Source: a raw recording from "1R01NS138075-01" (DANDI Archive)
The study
The authors image calcium activity of anterior cingulate cortex neurons, and record behaviour, in mice exposed to a mirror over five days, to study circuit mechanisms of mirror-induced self-directed behaviour.

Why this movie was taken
It is one of many recordings in that collection, an excerpt not chosen for its content. Mouse03 (adult C57BL/6J, freely moving) carries a head-mounted Inscopix nVista one-photon miniature microscope; this is deposited session 2, about 14 min into a 38 min recording. GCaMP6f brightens as calcium rises in active neurons. Left: fluorescence at fixed contrast. Right: the same field after slight smoothing, with diffuse background and each pixel's median over this clip subtracted, so grey levels show change from the clip's own baseline, not absolute brightness. The clip runs 0 to 59.45 s in 171 frames, about 0.35 s apart, each averaging 7 raw frames (about 20 per second), so faster events are blurred. Motion and bleaching were not corrected; tissue shifts can also produce bright or dark marks on the right. Scale is not recorded, orientation may be rotated or mirrored, behaviour is not shown, and the times facing the mirror are not marked.

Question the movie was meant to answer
Does fluorescence change during this minute of the mirror session, and if so where, when and for how long?

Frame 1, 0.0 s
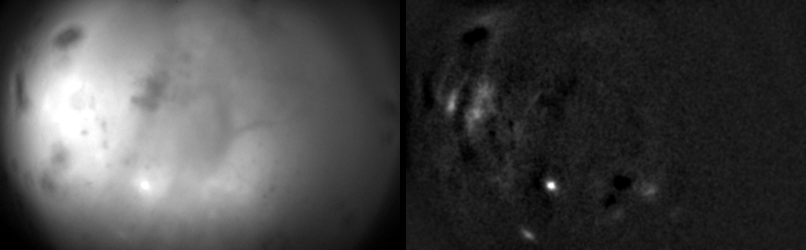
The anterior cingulate cortex is a midline frontal area whose excitatory pyramidal neurons and local inhibitory interneurons are linked with attention, action monitoring and responses to social and bodily cues. When a neuron fires, calcium enters through voltage-gated channels, binds GCaMP6f and brightens the cell; pumps and exchangers then clear it. In other recordings the signal rises within a few tenths of a second of a spike burst and fades over about a second or less, longer when firing is sustained, so it reports recent firing rather than single spikes. The experiment asks which cells are active while a mouse may be facing its mirror image.

At the start, one neuron is probably already active: a compact, soma-like spot stands far above its own clip median and is also visible in the raw fluorescence. A smaller elongated spot nearby and a faint one across the field may be weaker or deeper cells. The streaks in the brightest tissue are harder to assign: the tissue lies very close to its usual position, so movement is an unlikely cause, but without a clear soma they may be neuropil or out-of-focus cells. Soma-sized dark patches across the field sit below their typical level, so those cells are probably quieter now than usual. Most of the field is near its local baseline, suggesting sparse detectable activity, although the diffuse glow, which is brighter than usual in the raw image, can hide weak cells.

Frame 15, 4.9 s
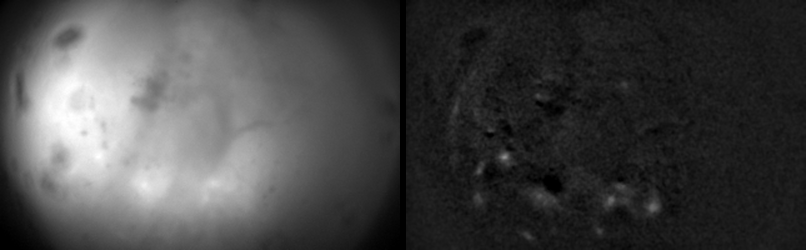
Activity passes among different neurons, while only a diffuse glow is shared across the field. The first cell dims steadily from the start and reaches its median by 2.4 s, a half-time of about 1.3 s; this is rather slow for GCaMP6f after one burst, so its firing probably tapered before pumps and exchangers cleared the calcium. Across the field one source peaks at 1.4 s, and an elongated one then rises from 2.1 s, peaks at 2.8 s and again at 3.8 s, probably two bursts. In the brightest tissue a second soma-like source emerges at 2.4 s, peaks near 3.1 to 3.5 s and is still fading at 4.9 s: a quick rise and slower decay at a fixed position, which fits a burst better than tissue movement. Its elongated neighbour brightens around 4.2 s.

The first cell's site is now darker than its median, so this cell or a broader overlapping source is probably more active later. The dark patch across the field largely fills in by 4.9 s; tissue shift then is only about a twentieth of a soma's width, so lower earlier activity explains it better than displacement. The raw glow swells over the whole field near 4 s. In other microendoscope recordings such background mixes neuropil, out-of-focus cells, blood flow and focus drift [PMC5871355], so it cannot be assigned to particular neurons. Without behaviour, none of this can be tied to the mirror.

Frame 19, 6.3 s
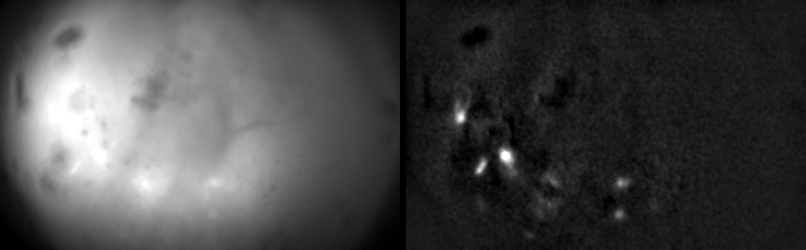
Two neighbouring neurons now probably fire in a sustained bout rather than a single brief burst. The round soma that peaked near 3.1 s and the elongated source beside it, both dim at 4.9 s, brighten together to 5.6 s. The round cell stays intense to 6.3 s, when the elongated one has begun to dim. The plateau in the round cell suggests spikes kept adding calcium faster than it was cleared. Shared input could explain the joint onset, but chance could too.

A third source joins later, building from a faint streak at 5.2 s to a compact spot at 6.3 s; its faint extension may be a process or neuropil. In the other active group, the elongated source fades as two more emerge by 5.6 s, one of them at the earlier dark patch, so activity still changes hands locally. Between the groups, the site of the first cell begins to brighten again by 6.3 s.

The large dark structure visible in the raw image also deepens at 6.3 s. It does not move; the tissue around it glows more brightly, so it behaves like an opaque shadow against a stronger background. The bright cells hold their positions and two show in raw fluorescence, so motion is unlikely to explain them.

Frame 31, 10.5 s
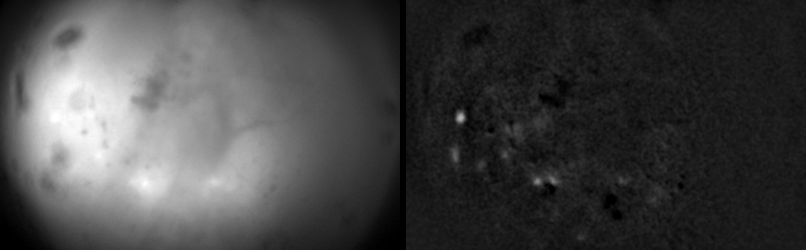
The active neurons wind down one after another, leaving the field quieter by 10.5 s. The round soma and its elongated neighbour fade together from 6.3 s and are almost gone by the end. A half-time near 2 s is slow for GCaMP6f after one burst, so their firing probably tapered off rather than stopping abruptly.

The third source outlasts them, staying intense from 7.0 to 9.4 s before dimming; its faint extension disappears while the soma is still bright. Between the groups, the patch that held the first cell is active again and peaks near 7.7 s. This source is broader and centred about a third of a soma's width from the first cell, far more than the tissue has shifted, so it is probably a second, overlapping neuron. As it fades, a spot beside it rises on its own to a peak near 10.1 s, which points to a further adjacent cell. In the group across the field, one source weakens sharply at 7.0 s, then peaks again around 8.4 s at the same site, consistent with one neuron firing twice.

An elongated source in the brightest tissue rises from 9.1 s, peaks at 9.8 s and is still fading at 10.5 s. Paired bright and dark marks along vessels show a slight tissue shift, but the shift is nearly constant while this source rises and falls, so real activity is more likely.

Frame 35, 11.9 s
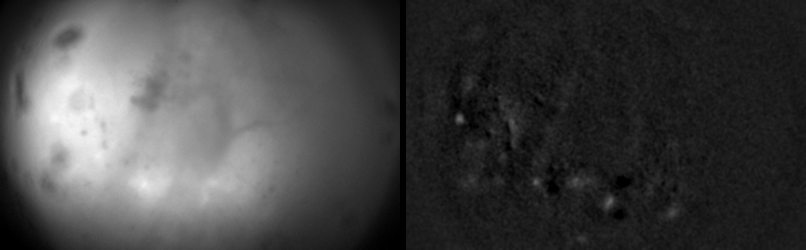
Activity passes to a new set of neurons while the sources still lit at 10.5 s wind down, and the diffuse glow of the whole field falls with them. The raw glow drops by about 3 to 5% between 10.5 and 11.9 s in bright and dim tissue alike. Less neuropil or out-of-focus activity could do this, but so could blood volume, focus or excitation light, so it is not evidence that the visible cells stopped together.

The bright soma in the brightest tissue dims steadily and its elongated neighbour is nearly gone by 11.5 s. In a close pair between the groups, one source vanishes by 11.2 s while the other fades more slowly, so they are probably separate cells.

Across the field, a site well below its median at 10.5 s shows a faint rise at 11.2 s, then peaks at 11.5 s and is visible in raw fluorescence. Its neighbour turns from weakly bright to dark, as if one cell began firing while the other went quiet. Nearby sources stay fixed, and the tissue shift is too small to create this contrast. The dark sites suggest cells often active elsewhere in the clip. A diffuse source between the groups and another farther out build through 11.9 s.

The elongated streak beside small dark vessels has a dark edge, so movement may explain it.

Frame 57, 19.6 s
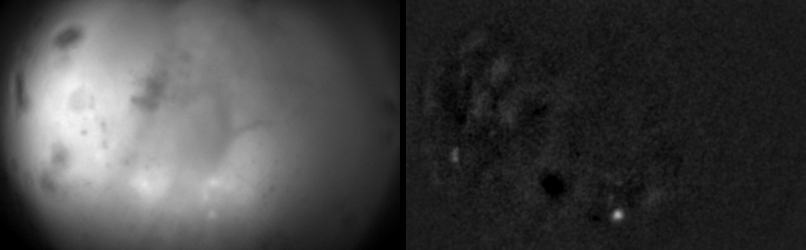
Activity passes through a local group of at least three neurons, with overlap rather than in a strict relay. The upper source, below its median at 11.9 s, and its elongated neighbour light together at 13.3 to 13.6 s. The upper one weakens, then stays strongly lit from about 15.4 to 17.1 s, while the neighbour falls to near baseline at 15.7 s. Both are bright at 17.1 s, so the neighbour has probably fired again. The third, dark through 15.7 s, joins by 18.2 s and is alone at 19.6 s, visible in raw fluorescence. Such independent timing at fixed sites favours separate cells over tissue shift; shared input may still couple them.

Between this group and the brightest tissue, the first cell's site turns bright by 12.9 s, fades after 14.0 s and is dark again from about 16 s. The source has the compact shape and position seen at 0 s rather than the broader form seen near 7.7 s, so the first neuron has probably fired again. This supports the earlier reading that some dark sites are frequently active cells gone quiet.

A small source in the brightest tissue flickers at 16.8 s, then peaks near 18.5 s and fades; it sits where the elongated source fired at 9.8 s. The long streak beside it lasts from about 17.8 to 18.9 s. The tissue is almost still then, so neuropil or an out-of-focus cell explains it better than movement.

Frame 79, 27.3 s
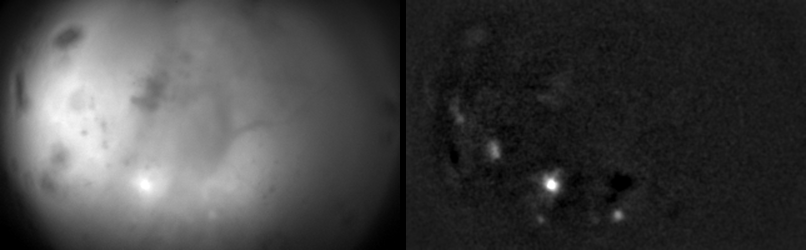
Separate neurons keep taking turns, and the clearest new event is a strong burst at the dark site between the groups. That site stays below its median through 26.2 s, then climbs to intense brightness by 27.3 s, in raw fluorescence too, which supports reading the darkness as a frequently active cell gone quiet. A compact source flares at the site's edge at 21.0 s and fades by 23.4 s while the rest stays dark, so closely packed neurons probably overlap there.

In the brightest tissue, the soma that fired from about 6 to 11 s switches on again between 21.0 and 22.0 s, also visible in raw fluorescence, then fades over about four seconds, suggesting its firing tapers off. Its brief extension may be a process; the diffuse source beside it, clearest at 25.2 s, remains ambiguous.

Across the field, the cell alone at 19.6 s dims, brightens again at 21.0 s and fades by 24.5 s. A neighbour takes over from 23.1 to 25.9 s, peaking at 23.8 s, and the elongated cell gives a short burst at 25.5 s. The first of these lights again at 27.3 s, probably with renewed firing. Near the brightest tissue a further source rises from 26.2 s and peaks at 26.9 s, just as the cell between the groups switches on; the overlap could reflect shared input or chance.

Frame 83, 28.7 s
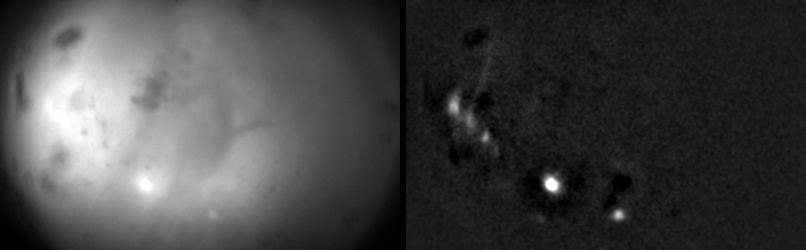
The neuron between the groups keeps firing strongly instead of ending its burst. Its soma grows brighter from 27.3 to 28.0 s and stays intense through 28.7 s in raw fluorescence too, longer than one brief burst would explain, so repeated spikes are probably still adding calcium. The core reaches the display's ceiling, so it could be rising or falling slightly unseen. The dark ring around it probably comes from background subtraction and should not be read as inhibited neighbours. Across the field, the relit cell also stays active and brightens by 28.7 s while the sites above it remain below their medians, so activity there is still selective.

In the brightest tissue, the source that peaked near 26.9 s fades steadily, while a compact neighbour emerges at 28.0 s and two sources farther along build through 28.7 s. This looks like a handover among several cells. The large dark structure nearby turns darker than its median at 28.7 s, but it keeps its position and sharpness; the surrounding tissue simply glows more brightly. Movement or refocusing is therefore unlikely to account for these rises.

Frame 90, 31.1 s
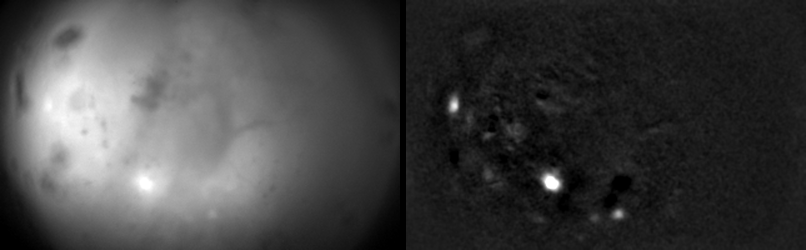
One soma in the brightest tissue separates from its neighbours as a strongly active neuron. It is near its peak from 29.0 s, is brightest around 30.1 to 30.4 s, visible in raw fluorescence too, then dims by 31.1 s. The diffuse source beside it peaks near 29.0 s and fades. The compact cell also peaks at 29.0 s, falls to about a third by 29.7 s and peaks again at 30.1 s before fading, probably a second short burst. These cells overlap in time but follow separate courses.

The neuron between the groups remains intense about four seconds after it lit up, which points to sustained firing. Across the field, the relit cell weakens to 30.4 s, then recovers by 31.1 s, so it too probably fires again, while the sites above it stay dark.

Relief-like bright and dark edges spread along vessels from 30.8 s, indicating a slight tissue shift. The new faint patches near the fading compact cell are therefore doubtful as activity.

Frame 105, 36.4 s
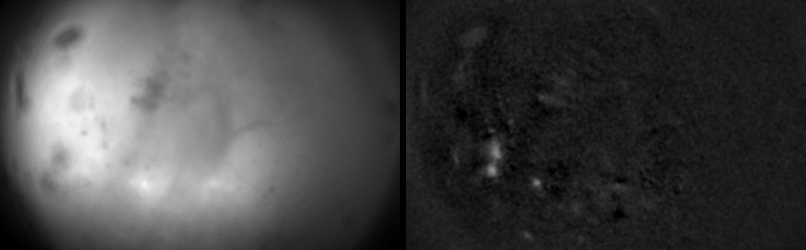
The strongly firing neuron between the groups winds down, ending a bout of roughly eight seconds. Its core stays at the display's ceiling to about 33 s, then falls to roughly a quarter by 35.7 s, too slowly for GCaMP6f clearance after one burst, so its firing probably tapered. A compact source beside it glows weakly at 33.6 to 33.9 s, lights clearly by 35.7 s and remains after the soma has faded at 36.4 s, strengthening the case for closely packed cells.

Across the field, a neighbour joins the relit cell by 32.2 s. The relit cell is nearly gone by 34.6 s, with the neighbour still weak. The dark sites above have mostly filled by then; the elongated one rises briefly at 35.0 s, a small burst, and the upper one darkens again by 35.7 s. An elongated source farther out is active from about 32.5 to 35 s, peaking near 33.2 s.

In the brightest tissue, the earlier soma fades by 33.6 s, and two adjacent sources emerge between 35.7 and 36.4 s, one of them where a cell fired near 26.9 s. They probably represent near-synchronous firing. The tissue shifts slightly as they appear, but too little to produce them, and the brightening over the large dark structure reflects weaker glow around it rather than movement.

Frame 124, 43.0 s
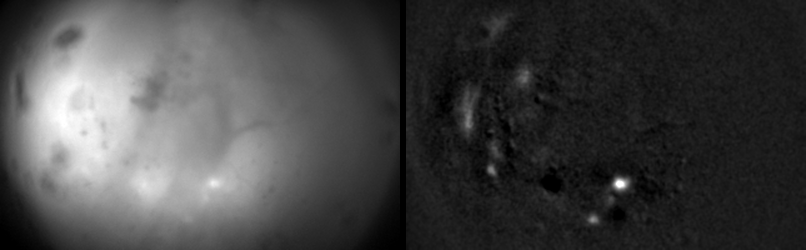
The two adjacent sources in the brightest tissue now behave like separate neurons with repeated bouts. The elongated one dominates at 37.4 s and both weaken by 38.5 s; the round one then surges by 39.9 s, both are bright at 40.9 s, and both fade. Their fixed sites and different courses make movement an unlikely cause.

Across the field, the upper neuron switches on by 36.7 s and surges three times, peaking near 38.1, 40.6 and 43.0 s with dips at 39.2 and 42.0 s, probably renewed spiking each time. Its elongated neighbour peaks at 38.5 s, falls to about a quarter of that by 40.2 s, peaks again at 41.3 s and fades, consistent with two short bursts. From 42.0 s the outer neighbour that was active at 32 s joins, while the third cell's site stays dark. Shared input could explain the overlap, but not identical firing.

The neuron between the groups stays below its median from about 37 s, so its bout has ended. A rounded source near the vessels emerges by 42.0 s and persists. A long streak in the brightest tissue builds from 42.3 to 43.0 s; the slight tissue shift is too small to produce it, but its shape leaves a process, neuropil or overlapping cells possible.

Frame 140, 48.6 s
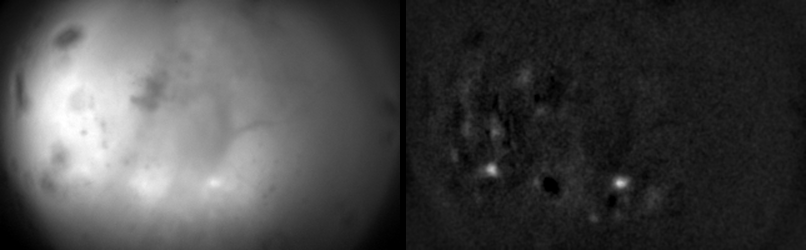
Activity keeps changing hands, and several neurons fire again at sites they used before. Across the field, the upper neuron fades from 44.1 s and falls below its median by 46.2 s, then relights by 47.6 s, so its long bout ends and a new one begins. The outer neighbour dips, then peaks near 45.5 s; the third cell, long dark beside it, lights briefly near 46.2 s, and both then fade.

In the brightest tissue, the long streak lasts from 43.0 s, is strongest near 45.5 s and then weakens. It holds its place while the tissue shifts first one way and then the other, so it is probably real activity in a process, neuropil or overlapping cells. A compact neighbour appears by 43.4 s, peaks near 44.1 s and slowly fades. Farther along, the round soma, gone by 45.8 s, flares again at 48.6 s.

Beside the still-dark neuron between the groups, a compact source peaks near 46.9 s, further evidence for a separate cell. The patch along the vessels at 45.8 s is less certain, as relief-like edges there mark the largest tissue shift so far. By 48.6 s the raw glow has risen over the whole field, including tissue with no distinct cells, so this part of the change cannot be assigned to particular neurons.

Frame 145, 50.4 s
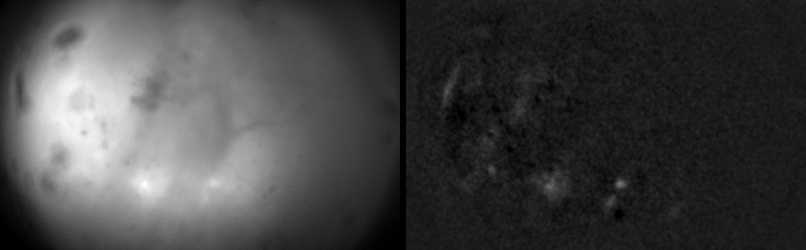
The neuron between the groups starts firing again after more than ten seconds of relative quiet. Its site is still well below its median at 49.7 s, the dark area shrinks at 50.0 s, and by 50.4 s it is above the median, with a matching rise in raw fluorescence. Such a fast rise at a fixed site fits spike-driven calcium entry. No compact soma stands out yet: the glow is wide, and may come from out-of-focus light, neuropil or more than one cell.

Across the field, the upper neuron peaks at 49.0 s, then fades. Its elongated neighbour goes from below its median at 48.6 s to bright by 49.3 s, then dims after 49.7 s, consistent with another short burst. The third cell's site is dark by 50.4 s, so these cells still keep separate timing.

In the brightest tissue, the relit soma falls to about a quarter of its peak over 1.4 s after 49.0 s, one of the quicker decays here and consistent with a brief burst. The field-wide raw glow that peaked at 48.6 s is gone by about 49.3 s. A curved streak builds near the edge from 49.7 s while the tissue barely shifts, so neuropil or an out-of-focus cell is more likely than movement.

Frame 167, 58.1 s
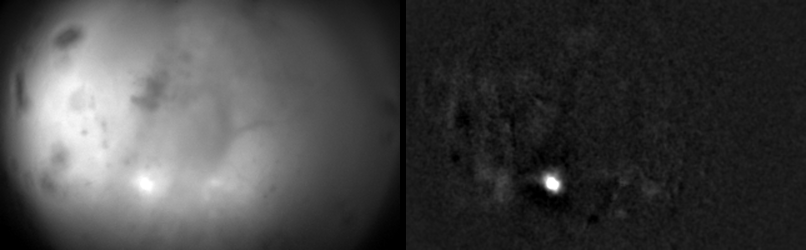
At least three closely packed neurons probably share the site between the groups and fire in separate bouts. The diffuse glow at 50.4 s gives way to a compact, intense soma by 51.1 s. The source then becomes two-lobed from 52.8 s, as a second centre peaks near 53.2 s where the edge source flared at 21.0 s. The main soma recovers by 54.2 s, while a spot to its side peaks near 54.6 s where a compact source lit at 36 and 46.9 s. Nearby structures hold still and each centre peaks at its own time, so overlapping cells explain this better than tissue shift. The cluster falls to weak patches by 56.0 to 56.7 s, then a soma flares strongly from 57.0 s, reaching the display's ceiling by 57.7 s, probably with a new burst.

Across the field, the upper neuron drops below its median by 51.8 s and stays there to 54.9 s, then fires one bout from 55.3 to 57.4 s, peaking near 56.0 s. Its elongated neighbour lights separately at 52.8 s and again at 56.7 s; both are quiet by 58.1 s. The two groups partly alternate, but too few times to infer inhibition.

The curved edge streak peaks near 51.1 s and fades by 54.2 s, its origin still uncertain; relief-like vessel edges near 56.0 s indicate a slight tissue shift.

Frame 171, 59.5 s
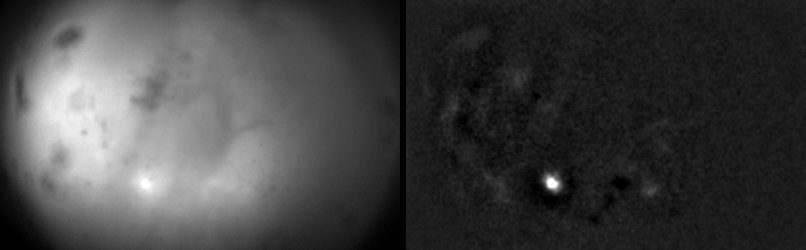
The neuron between the groups keeps firing as the clip ends, while most of its neighbours go quiet. Its soma stays intense from 58.1 to 59.1 s and has shrunk only slightly by 59.5 s, a slower loss than clearance after one brief burst should give, so continued spiking is probably still supplying calcium. The saturated core could hide smaller changes.

Across the field, recently active sites sink further below their medians from 58.4 s, consistent with calcium clearing after their last bursts. A weak source beside them rises, peaks near 58.8 s and has begun to fade, probably a short burst in another cell. Between the brightest tissue and the vessels, a diffuse patch also peaks weakly near 58.8 s, where a rounded source appeared around 42 s; its lack of a defined soma leaves neuropil or an out-of-focus cell possible.

Over the minute, fluorescence does change: a limited set of fixed sites fires repeatedly, for about one to eight seconds at a time, with largely separate timing. The diffuse raw glow also varies, highest in the first ten seconds. Whether any of this relates to the mirror cannot be judged without behaviour.

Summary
In cingulate cortex, spikes let calcium into neurons, GCaMP6f brightens, and pumps and exchangers then clear the calcium, so each bright soma reports recent firing. Over this minute, activity moves among a limited set of fixed sites rather than rising together. The site between the groups is bright from 0 to about 2 s, 6.5 to 10 s, near 13 s, from about 27 to 35 s, from 50.5 to 55.5 s, and from 57 s to the end. Its bright centre changes between bouts by more than the tissue shifts, so it probably holds at least three closely packed cells. Across the field, an upper neuron, its elongated neighbour, a third cell and an outer neighbour fire in overlapping but separate bouts: the upper one notably near 6, 8, 16, 38 to 44, 49 and 56 s, the third cell around 18 to 23 s and 27 to 34 s. In the brightest tissue, several somata flare, including at 3 to 10, 22, 30, 40 and 49 s, some of them twice. Slow decays, with half-times of about one to two seconds, suggest that firing often tapers. A diffuse glow over the whole field is highest in the first ten seconds, falls by 12 s and swells briefly near 48.6 s; its source is unknown. Tissue shifts are slight and explain the relief-like vessel edges, but not the bright somata or the main streaks.

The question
Yes, fluorescence changes during this minute, mainly at discrete sites in three areas, for about one to eight seconds at a time. The movie answers this clearly for the strongest cells: the site between the groups is bright at 0.0, 28.7 and 59.5 s but dark at 48.6 s, when the upper neuron across the field is lit. The raw fluorescence agrees. The answer is only partial for weak or diffuse sources, where neuropil, out-of-focus and overlapping cells remain possible, and for the field-wide glow, which in other microendoscope recordings can mix neuropil, blood flow and focus drift [PMC5871355]. Exact durations are limited by averaging, and peak sizes by display saturation. The movie cannot show whether any change relates to the mirror, because behaviour and mirror-facing times are missing.

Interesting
First, the site between the groups and the upper neuron across the field often alternate (28.7, 48.6 and 59.5 s); over the minute they are weakly anticorrelated (r about -0.4). This could reflect competing ensembles or different inputs, but both are bright around 8 s and both dark at 11.9 s, so confidence is low. Correlating their traces over all 38 minutes against time-shifted controls would test it; silencing local interneurons could then test inhibition.

Second, the site between the groups changes shape between bursts: a compact source at 0 and 13 s, a broader, offset one near 7.7 s, an edge source at 21 s, a side source at 36 and 46.9 s, and a two-lobed cluster at 52.8 s. Closely packed neurons with separate firing are very likely, since the offsets far exceed the tissue shift. Motion correction and source separation (such as CNMF-E), or two-photon imaging, could resolve them.

Third, some bouts last several seconds, such as 27 to 35 s. Bouts this long also occur in a recording from another session of this mouse, so they are not special to this minute. They could reflect persistent firing during a behavioural state, or overlapping bursts from adjacent cells. Sustained activity is fairly certain, its cause unknown. Full-rate traces from separated cells, aligned to synchronised video of grooming and mirror-facing, with non-mirror sessions as controls, would help distinguish these.

